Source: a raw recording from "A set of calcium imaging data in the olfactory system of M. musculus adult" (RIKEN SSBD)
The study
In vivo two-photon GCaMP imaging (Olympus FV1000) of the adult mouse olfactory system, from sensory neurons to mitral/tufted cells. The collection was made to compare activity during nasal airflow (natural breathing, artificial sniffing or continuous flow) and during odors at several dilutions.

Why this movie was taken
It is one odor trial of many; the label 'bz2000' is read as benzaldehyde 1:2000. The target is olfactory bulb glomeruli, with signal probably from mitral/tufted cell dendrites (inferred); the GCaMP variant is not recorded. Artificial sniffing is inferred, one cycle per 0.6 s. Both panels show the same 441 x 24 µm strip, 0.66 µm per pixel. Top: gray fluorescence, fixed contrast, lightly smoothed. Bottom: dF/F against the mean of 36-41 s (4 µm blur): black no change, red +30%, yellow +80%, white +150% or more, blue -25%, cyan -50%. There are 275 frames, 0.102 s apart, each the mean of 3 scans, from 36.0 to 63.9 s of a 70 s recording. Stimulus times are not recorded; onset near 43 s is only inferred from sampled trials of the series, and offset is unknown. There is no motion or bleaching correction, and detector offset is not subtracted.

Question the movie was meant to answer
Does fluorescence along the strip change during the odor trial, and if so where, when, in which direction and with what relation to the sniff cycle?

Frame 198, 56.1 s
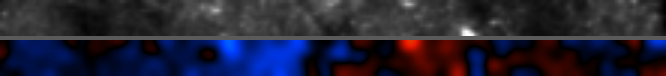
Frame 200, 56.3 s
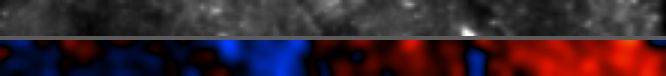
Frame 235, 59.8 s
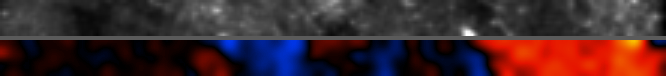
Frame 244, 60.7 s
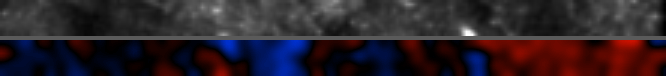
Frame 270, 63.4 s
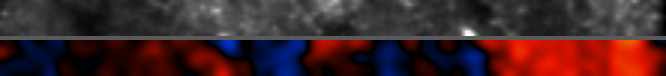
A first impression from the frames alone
Airflow-like pulses return larger than before odor and keep growing for several sniffs. Seen: before odor these tufts pulse about -8 to +10%. After suppression, peaks grow from about +10% at 55.7 s to about +33% near 59.8 s. They ease only slightly by 63 s, with troughs also above rest. A brief post-inhibitory rebound should be largest first and then decay, but this builds over about 4 s and lasts at least 8 s. Inference: sensory neurons may become more sensitive after a period of reduced drive (recovery from adaptation or benzaldehyde antagonism). Falling presynaptic inhibition, a changed airflow or a slow off-response could also explain it.

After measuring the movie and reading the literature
Silenced smell-circuit tufts come back stronger after odor
In one recording from a mouse smell center, nerve-cell tufts that pulse with nasal air went nearly quiet for about 12 seconds during an odor, then pulsed about 1.3 to 1.4 times as strongly as before on a raised resting level that built over a few seconds, although the tissue moved during the quiet period and this could have produced some of the effect.

What cannot be tested comes first: there is one odor trial, no blank, no valve or flow trace, no focus reference and no frames after 63.9 s. The cause is therefore open.

The far-end tufts are airflow-sensitive. They pulse at 1.66 Hz before odor, and in the airflow-step movie of the same strip their pulses rise to 1.5-2.4 times early in the step. During the odor trial their gray signal falls 40-50% and pulsing nearly stops from about 43.2 s. They resume at about 55.5 s, just after odor-excited neighbors begin to fall. I infer that the odor ended near 55.2 s.

The reader's numbers hold: color-panel peaks climb from +10% to +33% near 60 s and ease to +25 to +27%. But two components were merged. Measured from peak to neighboring troughs, 14 of 14 pulses at x 575-645 and 13 of 14 at x 500-570 exceed the pre-odor mean; 10 and 9 of 14 exceed the largest of 11 earlier pulses. The first are already 1.38-1.44 times normal, with no cycle-by-cycle trend to 60 s. What clearly builds is the slow mean, with tau 1.0-1.4 s. Evidence against a strictly flat pulse size is that tiles rise from 1.34 to 1.50 and a longer fit gives a mild rise. An injected constant pulse was recovered correctly. A slow mean does not exclude ordinary rebound: odor clearance, indicator kinetics and summation could shape it.

The main hazard is motion. Tissue moved at about 44-49 s while the tufts were dark, and texture in a weakly responding area fell to r 0.66. A brighter plane could turn ordinary recovery into apparent overshoot. Against this, 18 of 20 tiles match tuft to tuft at r > 0.8 and the effect remains, at 1.49 times mean and 1.51 times pulse size; the dark floor rose only 3-6% during much of the move. Yet mean and pulse size end scaled about equally, which is what a plane change predicts, and depth is unmeasured. I leave 30% for it.

In the airflow movie the opposite after-effect follows the step: pulses of 0.4-0.7 times and a lowered mean that partly recovers. This fits a gain that follows recent drive, but a flow change could also explain it.

Post-inhibitory excess is known: 4 of 7 odor-inhibited juxtaglomerular neurons in PMC3578271 fired above baseline after odor. Suppression of MT calcium usually accompanies reduced glutamate (PMC8059884). The probable source paper could not be read. I score this as a plausible new example of a known kind, unreplicated and confounded by motion.

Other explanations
1. Plane change (about 30%). For: motion occurred while tufts were dark; mean and pulse size both finish near 1.4-1.5 times; maximum best-match texture is still imperfect, so depth may differ; the odor movie's late plane matches the airflow movie slightly better than its early plane does (0.93 against 0.91 in these tufts). Against: dark floor rose only 3% and 6% between 45-46 and 50-52 s while left-end texture fell from about 0.90 to 0.66; matched tufts still show the effect; nine left-end blocks are 0.96-1.09 of their early brightness, so no uniform brightness gain. These do not exclude a local depth gain, a move before 45 s, or a floor held down by deepening suppression.
2. Network after-effect of neighboring glomeruli (about 15%). For: x 200-300 lies at -14% at 56-60 s while these tufts rise; x 370-455 has a brief off-response. Against: that off-response is over by about 59 s while the tufts peak near 60 s.
3. Airflow changed after odor (about 7%). For: size resembles raised flow. Against: flow-raised regions at x 120-180 and 200-300 are at -3% and -14%, but may be odor-adapted.
4. Residual odor or odor-off excitation (about 3%). Against: unchanged phase and immediate pulses.

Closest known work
Nearest opened: PMC3578271 (passages). Odor-inhibited juxtaglomerular neurons in mouse; 4 of 7 fired above the pre-odor rate after odor ended, with variable size; 11% of responding glomerular regions were inhibited and 2% had off-responses. Same: excess activity after odor suppression. Different: single-neuron spike rates. Left as possibly new: pulse size enlarged from the first cycle while the mean rebuilds over seconds, in an airflow-driven region, in one trial.
PMC8059884 (passages): suppressed MT calcium nearly always accompanied by suppressed glutamate input; no enlarged post-odor pulses in passages read.
PMC13116878 (passages): basal glomerular activity is partly airflow-driven; no overshoot in passages read.
PMC7335155 (passages): antagonism in sensory neurons; benzaldehyde rebound not found in passages returned.
PMC5719977 (passages): history-dependent mitral responses; no matching rebound in passages read.
PMC11908152 (passages): suppressed MT glomeruli; no rebound in passages read.
PMC4585128 (abstract opening only): habituation with reduced input, opposite direction.

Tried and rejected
Steady growth of pulse size as the main event: not supported by cycle counts, though tile and long-window fits suggest mild growth. Saturation: none. Phase shift: none. Sideways motion alone: real, but matched tiles keep the effect. Fit artefact from the rising mean: injection recovered 1.45-1.46. Whole-window drift estimates were unreliable where brightness changed; texture correlation used instead, but it also falls with dimming, so only weakly responding areas are informative. Raw-data handling: three-scan averaging leaves about six samples per cycle and cannot create a 12 s pause or overshoot; the cut black level inflates gray percentages; no 64-70 s frames, so the return to rest is unseen. Ten literature searches.

